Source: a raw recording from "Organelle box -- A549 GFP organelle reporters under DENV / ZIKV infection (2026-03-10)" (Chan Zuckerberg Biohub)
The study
Live A549 human lung adenocarcinoma cells, each well carrying one GFP-tagged organelle marker, were imaged in 3D every 6 h on a spinning-disk confocal, in two uninfected wells, one Dengue-infected well and one Zika-infected well per marker. The collection pairs organelle reporters with label-free phase under these conditions.

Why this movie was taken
It is one of 16 fields of the Zika-infected well with this marker, and was not chosen for what it shows; it may be uneventful. Left: GFP-tagged G3BP1, a marker for stress granules, as a maximum projection that may not span the whole cell depth (reduced in size, gamma 0.7, fixed contrast; the brightest parts can saturate). Right: label-free phase reconstructed from brightfield, one plane. 0.353 µm per pixel. There are only 4 frames, at 0, 6, 12 and 18 h after the first; filming began a few hours after virus was added, and the dose is not given. No channel reports which cells are infected. Cells can move, divide or detach unseen between frames. Bleaching, drift and focus are uncorrected. Fields of one well may overlap and are not independent replicates. Uninfected and Dengue fields were filmed in the same way for comparison.

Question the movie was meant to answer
In a well given Zika virus, do the distribution and brightness of G3BP1, and the shape and number of the cells, change over 18 h, and if so in which cells and when?

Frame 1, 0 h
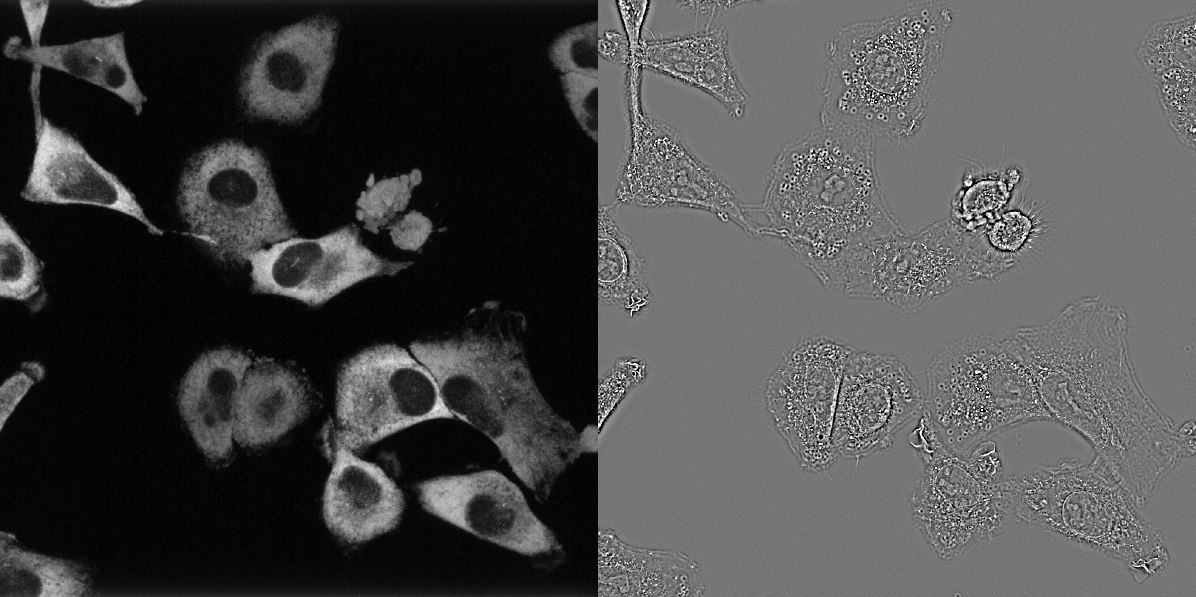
G3BP1 is an RNA-binding protein that normally circulates through the cytoplasm. When stress phosphorylates eIF2α and translation initiation stalls, mRNAs run off ribosomes and G3BP1 condenses with them into stress granules, typically within an hour and reversibly. Zika replicates on ER membranes, and its double-stranded RNA can trigger this pathway through PKR. The same RNA can instead activate RNase L, which in A549 cells makes small G3BP1 puncta that need neither PKR nor eIF2α phosphorylation [PMC7008361], so puncta alone will not name the pathway. Flaviviruses often suppress stress granules, and in other cell lines few or no Zika-infected cells showed them [PMC5531678, PMC6613768]. Six-hour sampling could also miss transient ones.

At this first time point, a few hours after virus was added, nearly all the spread cells look unstressed by this marker. G3BP1 is diffuse in the cytoplasm and largely excluded from the nuclei. One cell in the central cluster carries a few faint specks, too small and sparse to call stress granules. Small dark gaps mottle the cytoplasm of several cells, probably where vesicles or lipid droplets, visible in phase, exclude the protein. Brightness differs between neighbours, most simply through unequal reporter expression and cell thickness.

The exception is two touching, rounded bodies, one heavily blebbed, both filled with G3BP1 and showing no clear nucleus. Sister cells finishing division can bleb like this, and so can dying cells. One time point cannot decide, and nothing here identifies infected cells.

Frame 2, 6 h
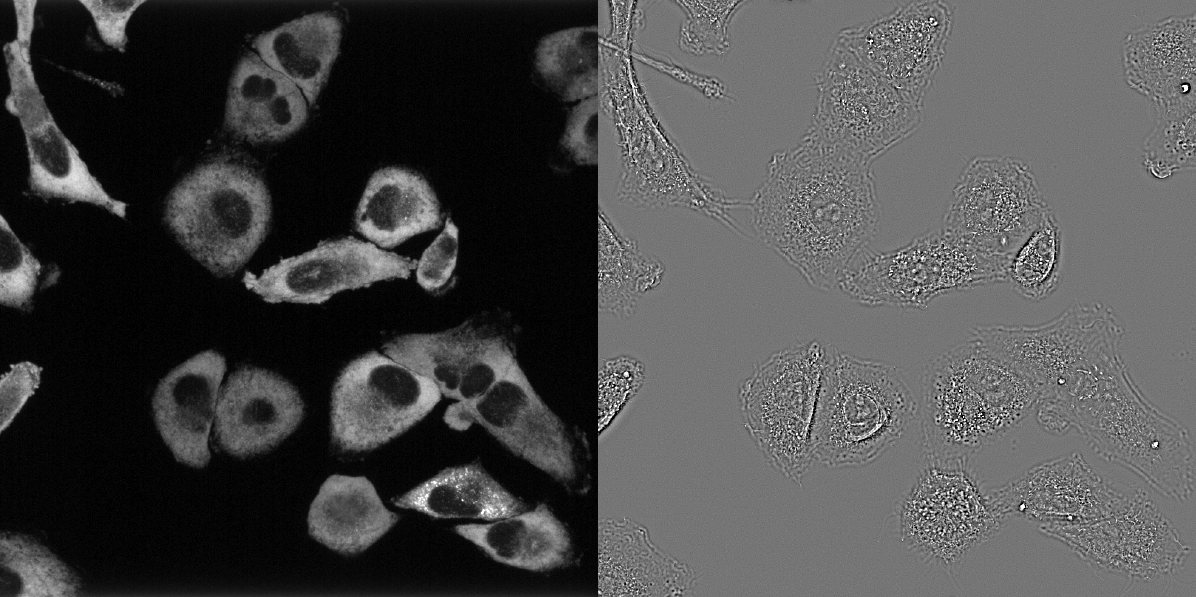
One cell in the lower cluster has condensed part of its G3BP1 into many small, bright cytoplasmic puncta, while the cell touching it and the rest of the field stay essentially diffuse. These could be stress granules, implying stalled translation, or the smaller RNase L-dependent bodies, which this marker alone cannot tell apart. Because its neighbour shares the same medium, the trigger is probably internal. Viral RNA sensed by PKR or by the RNase L pathway is one candidate, but division-related or spontaneous stress is another, and infection status is unknown. Movement and possible division leave its earlier identity uncertain.

Meanwhile the population is proliferating. The single cell at the top is now a contacting pair, and the broad cell in the central cluster also seems to have divided. One probable daughter in each place has a lobed or split nucleus, which could reflect faulty chromosome segregation; lobed nuclei are also common in the uninfected wells. The polygonal cell of the lower cluster has lost the sharp nuclear shadow its position showed at 0 h: G3BP1 in the middle is now about as bright as in part of the margin. In phase it is coarse and thick with no visible nucleus, so it has probably entered mitosis, when the nuclear envelope breaks down and cytoplasmic protein mixes in.

Two spread, unequal cells with intact nuclei occupy the place of the blebbed bodies, so these were more likely daughters finishing division than dying cells, though replacement by migrating cells is possible.

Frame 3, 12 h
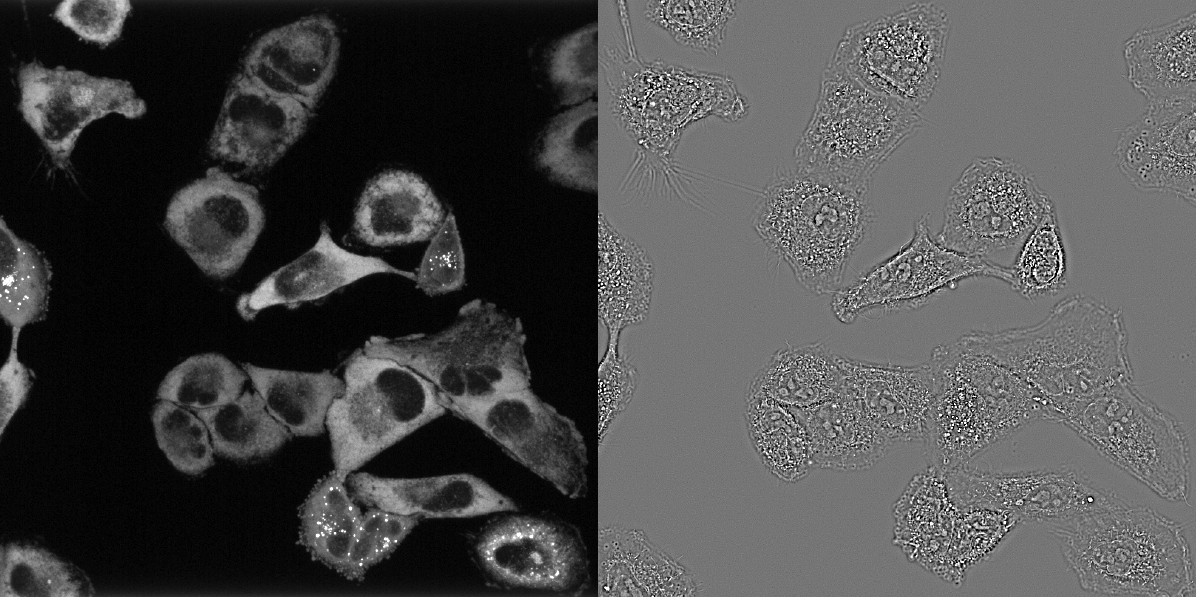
G3BP1 condensation is now appearing in several separate cells. Discrete puncta about 1 µm across fill a cell at the left edge, densest beside its nucleus, the small teardrop cell against the round cell, the lower clump and a cell at the lower right. Adjoining cells stay diffuse, again favouring a trigger inside individual cells. No cell in four uninfected fields of this marker fills with puncta at this time; those cells mostly carry one or a few specks by the nucleus. A response to rising viral RNA therefore fits, through PKR and stalled initiation or through RNase L, though these cells are not shown to be infected.

A second pattern also starts here. G3BP1 is concentrated in a broad, speckled patch beside the nucleus of the upper-left cell, roughly twice as bright as most of the cytoplasm around it, and the lower-right cell has a similar patch beside its nucleus.

The clump occupies the place of the probable mitotic cell and holds multiple nuclei, so it may be its daughters sharing one stress state. In the pair beside it, the originally granule-bearing cell cannot be traced securely: either its granules dissolved as its neighbour formed them, or the two exchanged places.

Growth continues: the pair left of centre has become four granule-free cells, probably by both dividing. The long upper-left cell has probably contracted, leaving retraction fibres. Granule-bearing cells remain attached, without obvious death.

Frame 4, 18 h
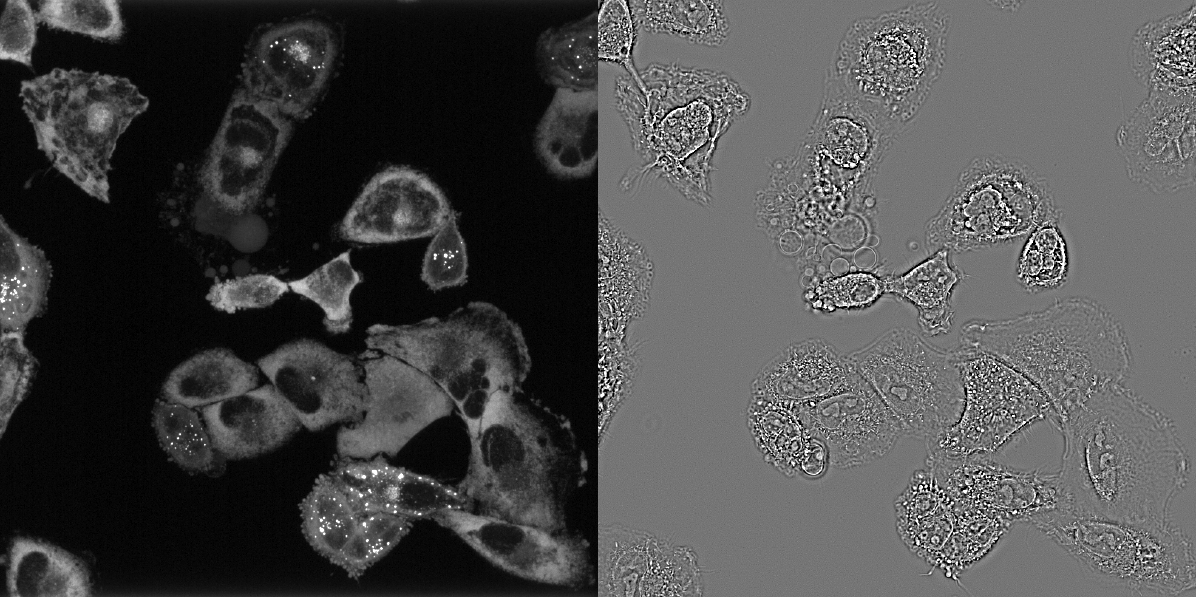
Several cells are now gathering G3BP1 beside the nucleus in broad, hazy patches, a pattern distinct from discrete granules. The upper-left cell's patch, present at 12 h, now stands out three- to fivefold because the cytoplasm around it has dimmed and become riddled with dark gaps. Clearer patches also mark both cells of the top pair, the round cell next to the teardrop cell, and the clump's elongated neighbour. In other work, Zika gathers remodelled ER beside the nucleus, increasingly from about 16 h after infection [PMC10754076], and G3BP1 co-localises with viral double-stranded RNA [PMC6613768]. Four uninfected fields show no such patches at this time, so these could mark infection, though a protein aggregate could look similar.

Granules are now also in the uppermost cell, a cell at the right edge, one of the four clustered cells and the clump's elongated neighbour. The uppermost cell and the elongated neighbour hold both granules and a patch. The left-edge cell, teardrop cell and clump still hold granules, suggesting a sustained or recurring response. The lower-right position is now granule-free: its cell may have dissolved its granules, or exchanged places with the diffuse elongated cell, since the granular cell now beside the clump has the same patch.

The cell below the top pair has apparently died, leaving swollen, faintly labelled membrane balloons. It had no granules at 12 h, so granules seen at six-hour sampling need not precede death. Division continues too: the spindle cell has probably become two cells joined by a thin bridge, and the large cell of the central cluster has lost its nuclear shadow and looks coarse and thick in phase, probably entering mitosis.

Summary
G3BP1 stays diffuse while mRNAs are being translated. When initiation stalls, it can condense with released mRNAs into stress granules; in A549 cells RNase L activation can also make small G3BP1 puncta [PMC7008361]. At 0 h it was diffuse in nearly every spread cell. At 6 h one lower cell held many puncta, and by 12 h they filled several separate cells: one at the left edge, the small teardrop cell, the multinucleate clump and a lower-right cell. By 18 h they had appeared in the uppermost cell, a right-edge cell, one of the four clustered cells and the clump's elongated neighbour, while the lower-right position looked clear. Granules touching diffuse neighbours suggest that each cell switches on its own response, perhaps through viral RNA and PKR or RNase L. G3BP1 also gathered in hazy patches by the nucleus, from 12 h in the upper-left and lower-right cells and in at least five cells at 18 h, possibly at viral replication sites. Growth continued: two cells left of centre became four by 12 h, the spindle cell probably divided by 18 h, and two cells looked mitotic, at 6 and 18 h. One cell apparently died between 12 and 18 h.

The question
Partly answered. G3BP1 distribution changed clearly: diffuse at 0 h, granular in one cell at 6 h, granular in scattered cells at 12 and 18 h, with perinuclear patches from 12 h. Four uninfected fields showed neither granule-filled cells nor such patches, while a second field of the Zika well showed both, so the change goes with the Zika well. It cannot be assigned to infection in any particular cell, because infected cells are unmarked and each condition is a single well or two. Bright spots reflect redistribution; the mean signal over cell area fell by about 24% (23% in the second Zika field, 2–13% in uninfected ones), and by about half in the top pair, though spreading, bleaching and expression also affect this. Cell number rose despite the apparent death. Cell-covered area grew by about a quarter, against roughly 45–90% in the uninfected fields, a comparison weakened by dimming and different starting densities. Six-hour gaps leave exact onset, granule lifetime and some cell identities unresolved.

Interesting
1. The hazy perinuclear patches coincide, in the uppermost cell and the round cell, with coarse material around the nucleus in phase at 18 h. Remodelled ER drawing in G3BP1 is plausible, and their absence from the uninfected fields helps, but confidence is moderate at best. Staining for double-stranded RNA, NS3 and an ER marker, in infected and uninfected wells, would test it.

2. The multinucleate clump carries granules throughout at 12 and 18 h, where a probable mitotic cell stood at 6 h. It may be one fused or incompletely divided cell, or tightly packed daughters sharing one stress state. I am confident of the granules but not of the cell boundaries, nor whether they are stress granules or RNase L bodies. Membrane labelling with imaging every few minutes would show the boundaries and whether granules persist; TIA1 staining, weaker in RNase L bodies, would help identify them.

3. The cell below the top pair left swollen balloons, suggesting lytic death or late breakdown after apoptosis, with no granules seen at 12 h. Death is fairly certain, its mechanism is not. Membrane-permeability and caspase reporters, followed by viral antigen staining, could separate these routes and link them to infection.

